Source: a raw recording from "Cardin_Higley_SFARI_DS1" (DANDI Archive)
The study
MeCP2 regulates gene expression; its loss causes Rett syndrome and its excess causes MECP2 duplication syndrome. The authors used widefield calcium imaging in awake, head-fixed mice to compare large-scale neocortical activity in control, CRISPR MeCP2 knock-down and MeCP2 overexpression animals.

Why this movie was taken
It is one of many recordings collected for that comparison, here from female knock-down mouse 20042. The session name suggests spontaneous activity only; no stimulus is listed, and no running or face-movement trace is given for this clip. The dorsal neocortex, both hemispheres, is seen from above (possibly rotated or mirrored). Left: GCaMP fluorescence (470 nm excitation), fixed contrast, gamma 0.7. Right: dF/F against each pixel's mean in this clip, -2.6% (black) to +3.1% (white), so brightness is relative to the clip, not to a resting baseline. Each pixel pools many cells. The authors corrected for blood-flow effects, but changes along the midline and rear veins are likely residual blood signal; mottling is noise. The clip is a 59.7 s excerpt: 200 frames, each averaging 3 raw frames (about 0.3 s), spatially subsampled, smoothed and enlarged; no motion or bleaching correction was added. Scale not recorded. It was not chosen for its content and may be uneventful.

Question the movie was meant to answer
How, if at all, does pooled calcium activity vary over time and across the two hemispheres in this awake knock-down mouse without a listed stimulus?

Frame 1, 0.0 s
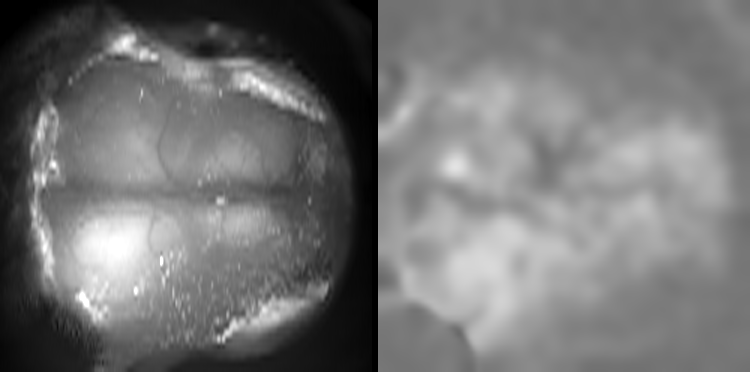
The dorsal neocortex of an awake mouse lies under the window, its two hemispheres separated by the dark midline, where the large sinus runs. When neurons fire, calcium enters through voltage-gated channels and, at active synapses, through NMDA receptors; GCaMP binds it and brightens. Each pixel therefore pools many cell bodies and much neuropil, and scattering can mix in light from neighbouring columns and even areas (PMC7647397). In other awake mice, left and right cortex fluctuate largely together, probably in part through callosal axons (PMC6510533); shared thalamic input and arousal-linked neuromodulators may add to this. The recording asks what such activity looks like without a listed stimulus when MeCP2, a chromatin regulator of neuronal gene expression, is reduced; one animal cannot show what the knock-down changes.

At the start, pooled calcium is about 1% above its clip average over nearly the whole exposed cortex of both hemispheres, though unevenly: a broad elevation covers the hemisphere with the brightest raw GCaMP, while the opposite one holds a compact focus near the midline and a weaker, wider rise toward the other end. The strong raw patch itself probably reflects expression, illumination or optical clarity, not greater firing. The darker midline strip is likely residual blood signal. A single frame cannot tell whether these elevations are growing, fading or spreading.

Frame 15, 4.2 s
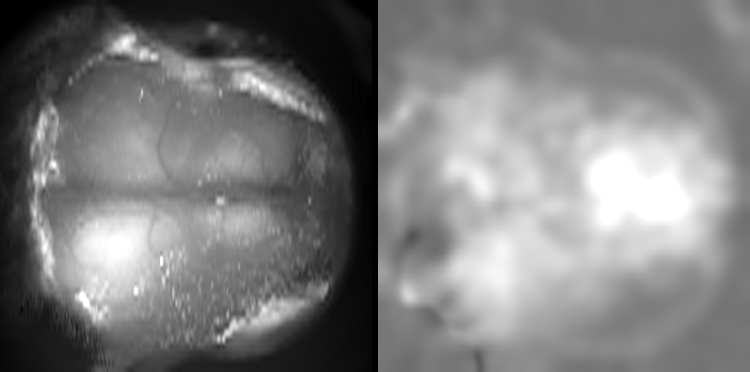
Both hemispheres stay in a raised state, about 1.2-1.8% above the clip average overall, and within it two regions become more active still. The hemisphere with the strongest raw GCaMP bursts locally: calcium there steps up to about 2.8% at 2.1-2.7 s and falls to about 1.6% by 3.6 s, while the matching site across the midline stays near 1.5%. Such a brief event would fit synchronous firing followed by calcium extrusion and uptake, perhaps driven by lateralised thalamic or local recurrent input.

Medial cortex toward the other end is recruited almost together with that burst rather than after it. It starts rising in the same frame, at 2.1 s, reaches about 3% at 2.7 s, dips briefly and outlasts the burst, and by 4.2 s it is strongly active on both sides of the midline. Callosal coupling or shared input could recruit both sides, but signal over the sinus itself probably includes scattered light or residual blood signal.

The window margin beside the bursting end fluctuates strongly between 2.1 and 3.9 s, so the mouse is probably moving. In other awake mice, cholinergic and noradrenergic axons become active across dorsal cortex with facial movement and running (PMC10238096); such input could sustain the general elevation seen here.

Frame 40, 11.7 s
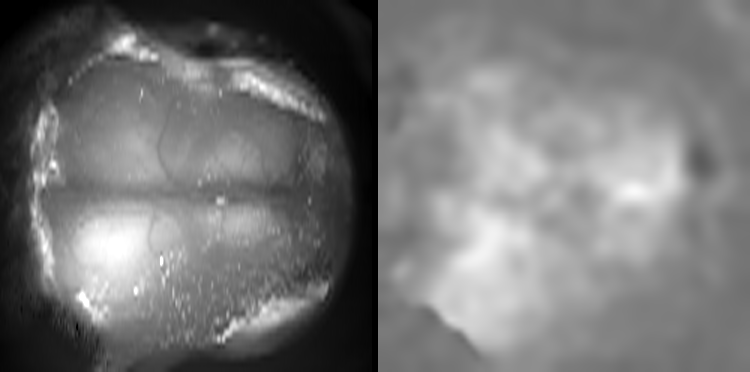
The strong-GCaMP territory is recruited again and again without the cortex leaving its raised state. Calcium there reaches about 3.1% at 6.6-6.9 s, 2.8% at 8.4 s and 3.7% at 9.0-9.3 s, its widest burst, but between bursts it falls only to about 1.7-2.5%. The neurons therefore do not return to quiet; bursts ride on sustained activity in both hemispheres.

The matching area across the midline rises each time, by roughly half to three fifths as much at 6.6 and 9.0 s. Callosal or shared thalamic drive may recruit both sides unequally, although weaker expression there, diluted by background fluorescence, could also shrink its dF/F.

Medial cortex at the other end never clears either: it eases to about 2.1% by 5.4 s, then reaches the display limit again at 9.9-10.2 s as the large burst subsides, and falls to about 2.2% by 11.7 s. Two successions of this kind hint at linked networks but do not establish coupling, and the midline focus may include residual blood signal.

The window margin keeps flickering until about 11 s, and calcium over the whole cortex begins to decline from 10.5 s. Movement and the arousal that goes with it are therefore plausible drivers of the sustained elevation.

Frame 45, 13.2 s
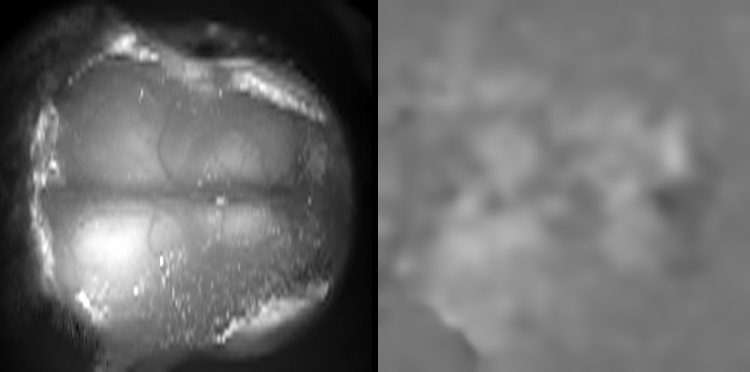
The raised state that has held for some 13 s now ends, and it ends on both sides. From 11.7 to 12.6 s calcium is still about 1.1% above the clip average overall, highest in the strong-GCaMP territory and in medial cortex at the other end (both roughly 2%), with a weaker elevation across the midline from the former. Between 12.6 and 13.2 s it drops everywhere: the strong-GCaMP territory falls from about 2.2 to 0.9%, its counterpart from 1.2 to 0.5%, and medial cortex at the other end from 1.9 to 0.3%.

So fast and widespread a drop suggests that firing fell across many areas, letting pumps and exchangers clear calcium and GCaMP release it. The window margin became still by about 11.7 s, a second before the drop, so the end of a movement, with loss of the arousal-linked input that accompanies it, is a plausible cause. In another knock-down mouse of this dataset, calcium likewise fell across cortex within about a second of a run ending. Without a behavioural trace here, this remains a guess. Small dark patches near the midline may be residual blood signal rather than local silencing.

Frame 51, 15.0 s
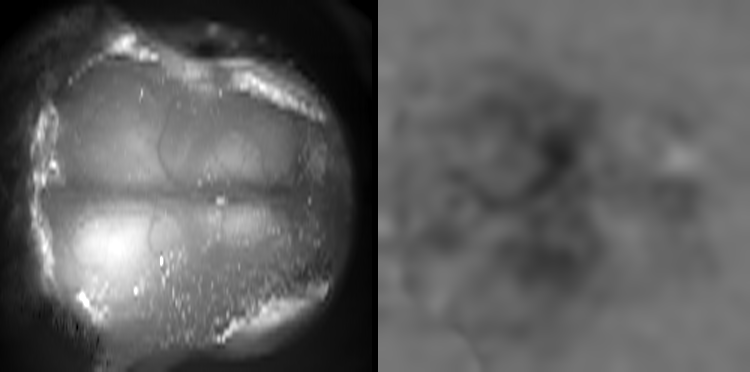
Cortical activity does not stop in one step: after the drop at 13.2 s, both hemispheres hold a modest calcium elevation for about a second, then slide below their clip average. The strong-GCaMP territory and medial cortex at both ends stay mildly raised through 13.8-14.1 s. The fall starts by 14.4 s in central cortex on both sides of the midline and deepens and widens by 15.0 s, while a small focus at the other end of the weaker hemisphere stays slightly elevated.

Its bilateral spread fits a shared loss of excitatory or arousal-linked drive, leaving fewer neurons firing while calcium is cleared. Below average does not mean silent, because the long raised period with its bursts lifts that average. The darkest arc lies close to a surface vessel and the midline, so residual absorption from blood volume, which typically rises a second or two after activity, could deepen the dip.

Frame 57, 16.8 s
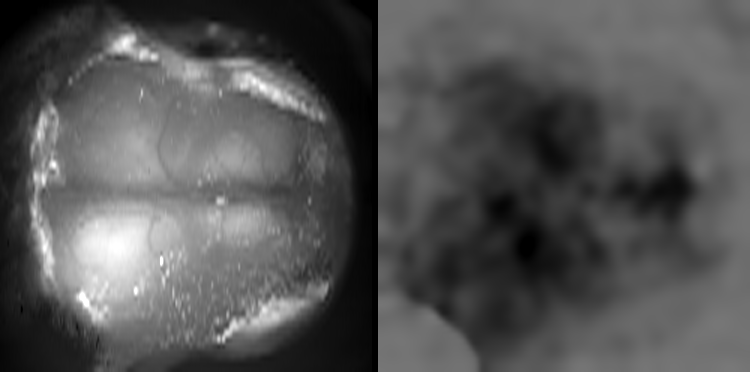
Cortical activity stays in a low state rather than rebounding into another burst, and then drops further across both hemispheres. The dip eases at 15.6-15.9 s, when much of the cortex returns close to its clip average, so the slide noted at 15.0 s did not simply continue. The small focus that was still raised then has faded by 15.3 s. Calcium drifts slightly lower at 16.2-16.5 s, then falls abruptly by 16.8 s in central cortex on both sides and in the strong-GCaMP territory, the region that burst earlier.

A shared withdrawal of thalamic or arousal-linked drive would probably lower firing in both hemispheres together, while pumps and exchangers clear the remaining calcium. No burst precedes this 0.3 s fall, so blood volume could contribute; the window margin is still, which makes movement a less likely source. The darkest spots, especially along the midline, shift between frames and probably reflect residual vascular signal more than local silencing.

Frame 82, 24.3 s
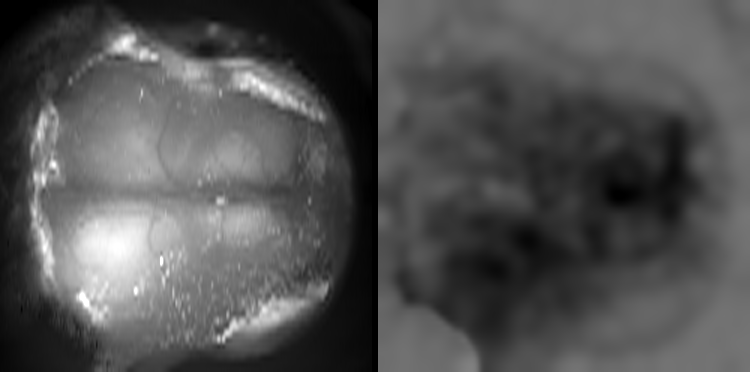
The cortex stays in a prolonged low state lasting more than seven seconds, and both hemispheres rise and fall together within it. Calcium is about 1.8% below the clip average overall at 18.0 s, partly recovers by 19.5 s, then sinks to its deepest levels at 20.4 s and again at 21.6-21.9 s. By 24.3 s the low has eased only to about 1.4% below average, with no burst.

The deepest troughs lie in the two regions that were most active earlier: the strong-GCaMP territory, down to about -2.7%, and medial cortex at the other end. These populations probably swing furthest between synchronous firing and relative quiet as recurrent or thalamic drive changes, although residual blood signal may add to the midline low. The site opposite the strong-GCaMP territory follows closely, at about -2.2% at both 18.0 and 20.4 s and -1.9% at 21.9 s. So the two sides share the low, and the smaller excursion there may owe much to weaker, more diluted expression.

Lower arousal could underlie this bilateral state, though it is untested. The window margin shows no flicker, so movement is an unlikely cause.

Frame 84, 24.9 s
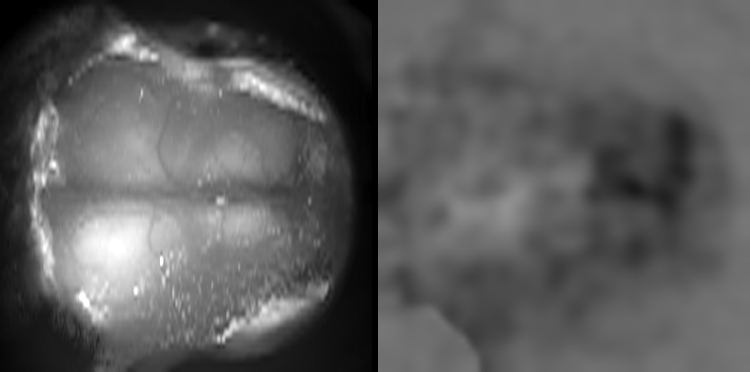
Firing is probably picking up again across both hemispheres, bringing cortex out of its low state, though this is a return toward the clip average rather than a burst. Medial cortex moves first: by 24.6 s calcium is rising beside the midline, while the strong-GCaMP territory stays deeply low. Within the next 0.3 s that territory recovers too, and its medial part edges just above average while its lateral part, having regained more than 1%, is still about 0.9% below.

A step this fast and bilateral suggests renewed common drive, such as thalamic or arousal-linked input, letting calcium enter faster than pumps remove it. The medial lead could reflect earlier recruitment there, but signal crossing the sinus may include scattered light or residual blood signal, and one frame's lead does not establish spread.

Cortex at the other end, mainly in the weaker hemisphere, does not recover equally. Its sharply bounded low near the midline probably contains residual vascular signal, so it need not mean local silence.

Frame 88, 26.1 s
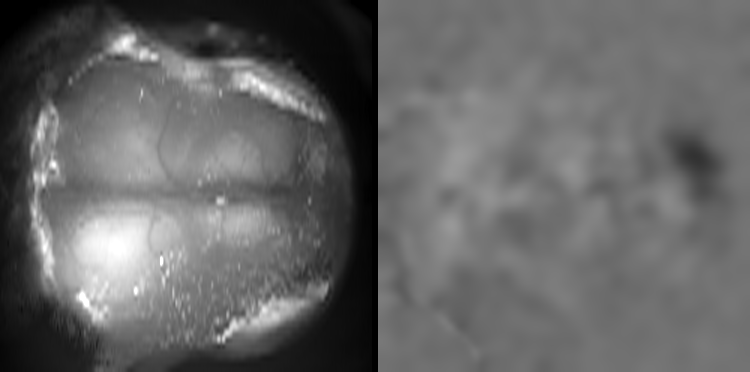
Cortex completes its exit from the low state but settles near its clip average instead of bursting. The recovery is uneven in time. At 25.2 s calcium is mildly raised at the strong-GCaMP end in both hemispheres, so the weaker side joins the rise that began medially. This elevation shrinks toward the midline by 25.5 s and has largely faded by 25.8 s. Cortex at the other end lags, staying low through 25.5 s and reaching roughly average only by 26.1 s.

A brief shared drive, perhaps thalamic or arousal-linked, may have lifted firing without recruiting enough recurrent excitation to ignite a burst. The resulting level probably reflects moderate, less synchronous firing, though pooled calcium cannot separate that from fewer active cells.

The sharp low beside the midline has dissolved, while a compact one persists near the far margin of the weaker hemisphere. Its small size and edge position suggest residual venous signal, but local quiet remains possible.

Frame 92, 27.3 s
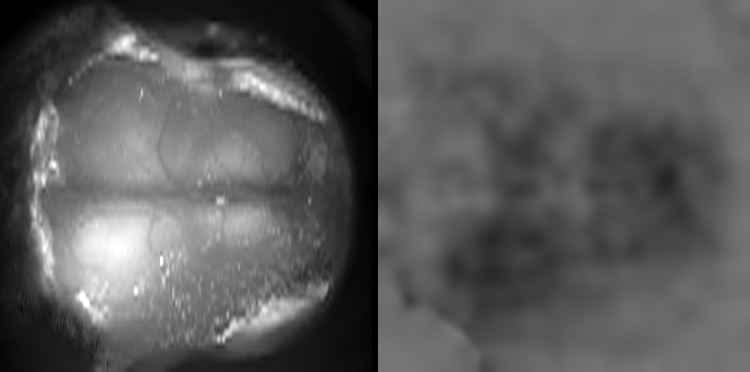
Cortex falls back into the low state, so the exit I called complete at 26.1 s was only a reprieve of about two seconds. Calcium stays close to its clip average through 26.7 s. It dips slightly by 27.0 s in the strong-GCaMP territory and at the other end, then drops across both hemispheres by 27.3 s. The strong-GCaMP territory and the other end, especially in the weaker hemisphere, fall furthest.

This resembles the abrupt drop at 16.8 s, again with no burst beforehand. A repeated withdrawal of shared thalamic or arousal-linked drive is a plausible cause: fewer neurons fire, and calcium clearance outpaces entry. Parts of the midline stay nearer average than the flanking cortex, so signal over the sinus alone cannot explain the fall, though cortical blood volume or movement could contribute.

The compact low at the weaker hemisphere's far margin fades by 27.0 s, before the wider drop, so it was probably a separate local fluctuation, perhaps vascular.

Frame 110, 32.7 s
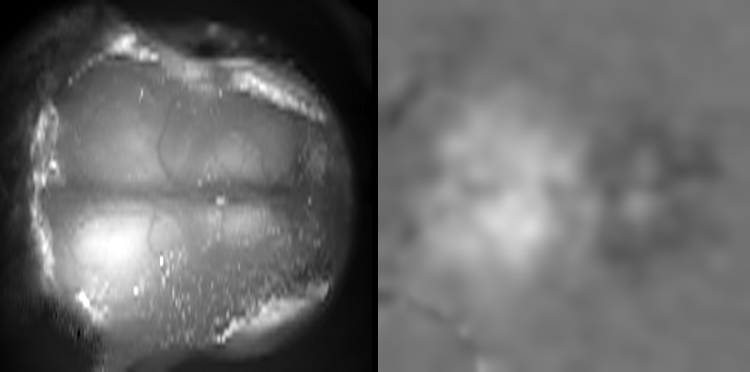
Cortex breaks out of its low state with a bilateral surge, but only at the strong-GCaMP end. Calcium first sinks further, reaching its deepest point around 29.1 s in the strong-GCaMP territory, central parts of the weaker hemisphere and the other end. It then climbs slowly and unevenly through 31.8 s, dipping again at 30.3 s, when much of the cortex is still below average. It nears average at 32.4 s, and by 32.7 s both hemispheres at the strong-GCaMP end are well above it, most strongly in the medial part of that territory.

A slow return of excitability followed by abrupt shared thalamic, callosal or arousal-linked drive could produce this sequence. Within the last 0.3 s the weaker hemisphere gains about 0.9% against 1.4% in the strong territory, roughly the same share as in the 9 s burst. Its smaller response may therefore be largely a fixed matter of expression and background, and it is the nearly one-sided burst at 2.1-2.7 s that stands apart. The other end stays mostly low except for a small near-midline focus, so the drive is not cortex-wide. The window margin flickers briefly, far less than in the first 11 s, so a small movement may accompany the rise.

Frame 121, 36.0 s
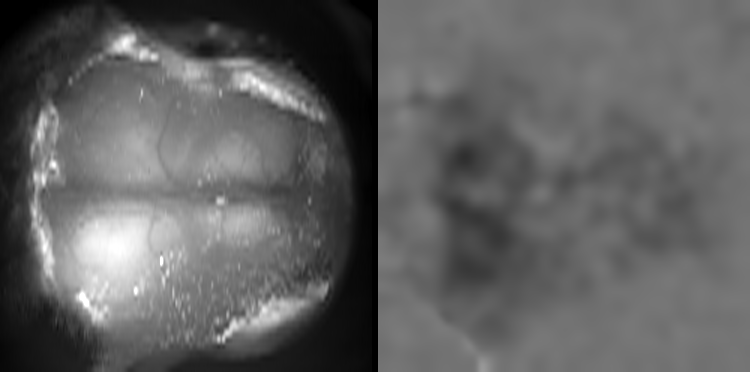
The surge travels a short way across cortex, ends, and leaves the areas that burst below their clip average. Between 32.7 and 33.3 s the most active zone shifts toward the outer part of the strong-GCaMP end in both hemispheres and peaks medially in the strong territory. A spreading wave through local recurrent axons could do this, but so could sequential thalamic drive to neighbouring areas. By 33.9 s calcium has fallen close to average on both sides, so synchronous firing probably lasted only about a second.

Cortex at the other end loses its low as the burst fades, but does not surge; the thin raised strip along the midline at 34.2-35.4 s is more likely residual blood signal.

A second, slower decline follows from 34.8 s. By 36.0 s it is deepest, on both sides, where the burst had been. Synaptic depression or potassium-driven hyperpolarisation could restrain those neurons, but delayed blood-volume absorption would have the same location and timing. The compact low near the midline of the weaker hemisphere at 35.4 s looks vascular.

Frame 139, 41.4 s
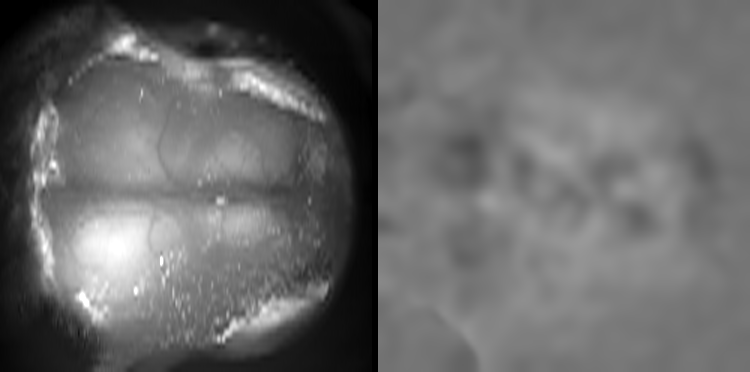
Cortex hovers just below its clip average, with brief dips and no burst. The post-burst low lifts by 37.8 s, when much of both hemispheres sits near or slightly above average. The two ends then part for a moment: at 38.4-38.7 s calcium falls in the strong-GCaMP territory and near the midline while the far part of the other end is mildly raised, so regional inputs can differ along the cortex. This dip eases by 39.6 s. A deeper one at 40.2-40.8 s covers the strong-GCaMP end on both sides, reaching about -1.3% in the strong territory, and by 40.8 s takes in central cortex and the other end too. Within 0.6 s it reverses, and by 41.4 s central cortex is mildly raised, though small lows remain at the strong-GCaMP end.

The 40.2-40.8 s dip resembles the one at 36.0 s but has no visible burst before it, so neither post-burst depression nor delayed blood volume is needed to explain such lows. Brief bilateral withdrawals of thalamic or arousal-linked drive remain plausible, with blood signal a possible contributor.

The far margin of the weaker hemisphere turns compactly low at 37.5-37.8 s, then raised at 40.5 s; this recurrence at the edge favours a vascular or motion source over neuronal firing.

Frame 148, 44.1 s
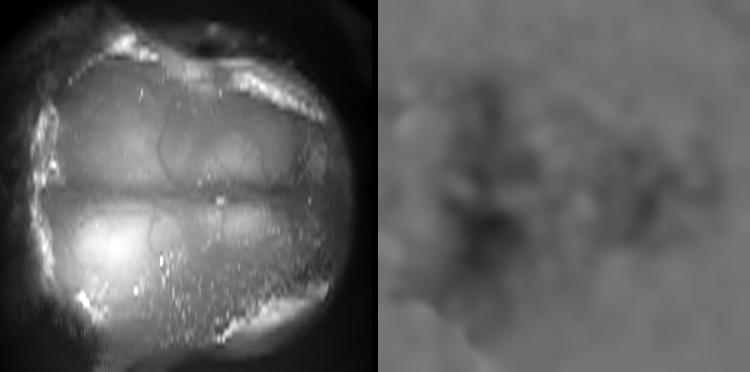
Cortex drops back into a low state in two steps, mainly in the populations that burst at the strong-GCaMP end. At 41.7 s much of both hemispheres is mildly above its clip average. By 42.3 s calcium has fallen on both sides, half a percent of it within 0.3 s, and then holds for about a second. From 43.5 s it sinks again, and by 44.1 s it is about 1.0% below average in the strong-GCaMP territory, with a weaker counterpart across the midline and a modest low in cortex at the other end.

Steps as quick as this fit sudden losses of shared thalamic or arousal-linked drive, with fewer neurons firing while calcium is cleared, better than a gradual taper. Slow blood-volume absorption could add to the second sag but would not readily produce the first step. Again no burst precedes the fall, and outer cortex stays nearer average, so the low is regional.

A compact dark spot at the far end of the weaker hemisphere is strongest at 42.6 s and gone by 43.2 s. It recurs where a similar spot appeared before, which suggests a vascular or motion source rather than local silencing.

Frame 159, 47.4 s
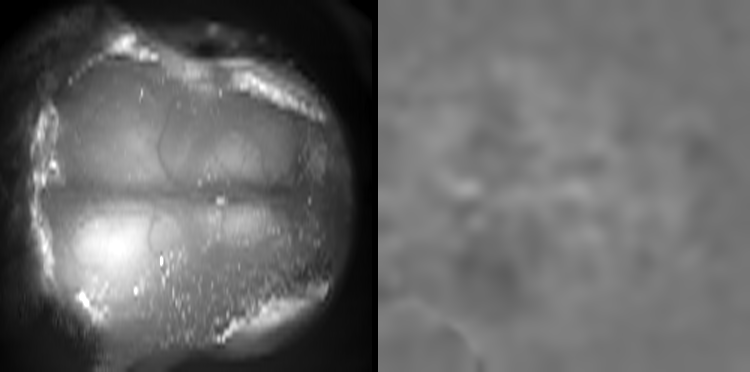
Cortex leaves the low state about as abruptly as it entered, again without a burst. The low eases briefly at 44.4 s but returns at 44.7 s, deepest medially in the strong-GCaMP territory at about 1.1% below the clip average, with patches at the other end. By 45.3 s calcium has risen across both hemispheres to near average, and most of that gain comes within the first 0.3 s. Sudden falls and equally sudden recoveries fit shared drive, perhaps thalamic or arousal-linked, that is withdrawn and then restored, with calcium entry again matching clearance. Slow blood-volume change alone would less readily explain so quick a lift.

The strong-GCaMP territory recovers least: it stays slightly low at 45.6 s, dips again at 46.8 s, now somewhat farther from the midline, and eases by 47.4 s. These neurons probably remain more weakly driven, or local blood volume still absorbs some signal. The small raised spots along the midline at 47.4 s are more likely residual blood signal than renewed firing.

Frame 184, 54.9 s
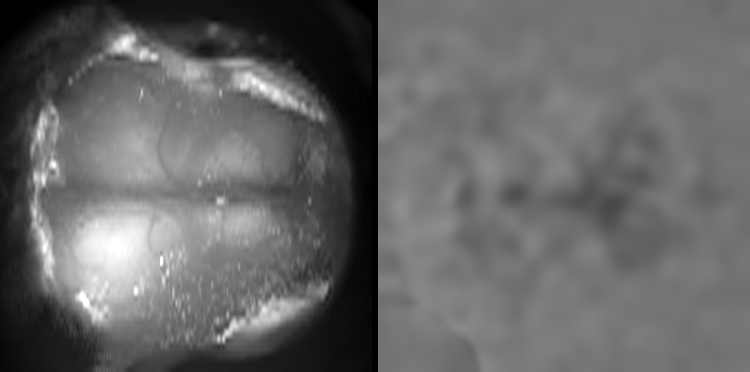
Cortex dips repeatedly below its clip average and recovers each time, without bursting. Lows come at 48.6, 50.1, 51.0, 52.5 and 53.7 s, separated by returns toward average such as 49.2-49.8 and 51.6 s. In the strong-GCaMP territory they reach only about 0.6-0.8% below average, under a third of the trough near 20 s, so these are shallow fluctuations. The 50.1 s dip appears within 0.3 s and is bilateral, and at 52.5 s the low covers both ends of both hemispheres, with central cortex less affected. Brief reductions of thalamic or arousal-linked drive could lower firing on both sides, though blood volume may contribute.

The two ends then separate. The strong-GCaMP territory is still low at 53.7 s but slightly above average by 54.3 s, while cortex on both sides of the midline at the other end remains about 0.6% low, easing by 54.9 s. A single global change in drive would not explain this; regional inputs or local excitability probably differ.

The sharp arc at 49.8 s and the compact midline lows at 53.7 and 54.9 s look vascular rather than like local silencing.

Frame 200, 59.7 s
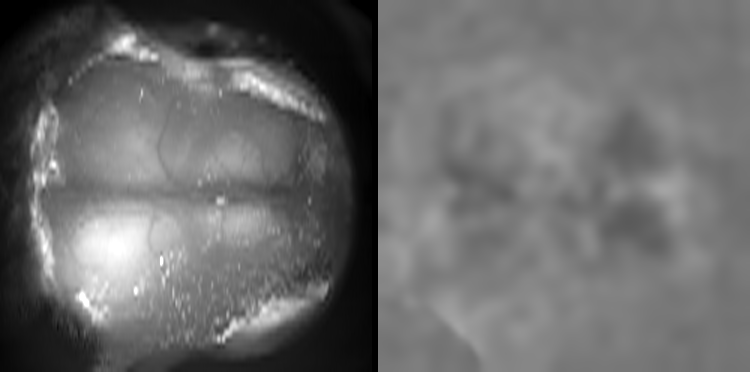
The cortex ends the clip near or slightly above its average, without another burst, apart from small lows in matching regions of the two hemispheres. The strong-GCaMP territory dips by 56.4-56.7 s, joins a mild bilateral rise at 57.6 s, dips again at 58.2 s, and from 59.1 s lies slightly above average, as do its counterpart and central cortex. Cortex at the other end stays close to average as a whole, but paired patches beside the midline are about 0.2-0.4% low from 57.9 to 58.8 s and still visible at 59.7 s, flanking a mildly raised midline.

Such pairing fits reduced firing in mirror-image areas that share callosal or thalamic input, although bilateral blood-volume changes could look alike. The raised midline strip and the brief focus at the far margin at 58.8 s are more likely vascular or motion signal.

Across the minute, a raised state carrying several bursts fills the first 13 s, a deep low follows, one surge comes near 33 s, and later dips are shallow. The hemispheres move together throughout, with smaller swings on the weaker side; only the first burst is nearly one-sided. Lows become shallower with time and the cortex does not drift downward, so bleaching does not explain them. Whether MeCP2 knock-down shapes this pattern requires the control animals.

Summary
Cortical neurons take up calcium when they fire, and GCaMP reports it pooled over many cells and neuropil. Recurrent, callosal and thalamic connections, together with arousal-linked neuromodulators, can make areas rise and fall together.

In this mouse, both hemispheres began in a raised state, averaging about 1.5% above the clip mean for some 12 s. Bursts rode on it. The strong-GCaMP territory burst nearly alone at 2.1-2.7 s, then with a weaker rise across the midline at 6.6-6.9, 8.4 and 9.0-9.6 s. Medial cortex at the other end rose with the first burst, outlasted it, and strengthened again as the largest one subsided. The window margin flickered, probably with movement, until about 11 s. Calcium then declined, and between 12.6 and 13.2 s fell on both sides.

A low state followed, deepest at 20-22 s, with a non-bursting reprieve at 24.9-26.7 s and another trough near 29.1 s. A bilateral surge at 32.7-33.3 s shifted outward and ended by 33.9 s. Afterwards cortex stayed near average, with shallow, brief, mostly bilateral dips and no further burst. Waxing and waning shared drive is a plausible cause, but was not measured.

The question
The movie answers this partly. Pooled calcium varies over a fraction of a second, over several seconds, and between states lasting ten seconds or more. The hemispheres move almost together: matching areas around the strong-GCaMP territory correlate at 0.98, the weaker side swinging about 70% as far. The burst at 2.1-2.7 s is the clear lopsided exception. After 36 s the two ends of cortex differ more (correlation about 0.7) than the two sides (over 0.9), as at 38.4 and 54.3 s. Strong left-right likeness is not special to this animal: a control clip from the dataset shows it too.

Unequal expression, residual blood signal and movement limit how far dF/F can be read as firing; no downward drift suggests strong bleaching. Behavioural state was not recorded for this clip, and one knock-down animal cannot show an effect of MeCP2.

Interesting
First, the raised state and its bursts coincide with the flickering margin and end within about two seconds of its stopping; another knock-down mouse shows a similar cortex-wide fall when running stops. The early activity may therefore reflect movement and arousal. I am fairly sure of the coincidence, less of the cause. Later lows come and go within a frame or two (27.3, 42.3, 45.0 s) with no such flicker, so other shared inputs may act too. Pupil, whisking and running measurements, alongside calcium-independent reflectance, would test this.

Second, the burst at 2.1-2.7 s barely engages the opposite hemisphere, whereas those at 6.6, 9.0 and 32.7 s raise it by about half to three fifths as much. Callosal or thalamic coupling may vary, or the first burst may have had a lateralised input. I am moderately sure of the difference, which rests on one event, but unsure of its cause. Bilateral electrode recordings with reversible callosal silencing, compared with controls, would test it.

Third, the active zone moves outward at 32.7-33.3 s, and the same areas are low by 36.0 s. This could be a travelling wave followed by depressed excitability, or sequential thalamic input followed by delayed blood absorption. My confidence is low, from one event. Faster imaging of many events with laminar electrodes would separate these.

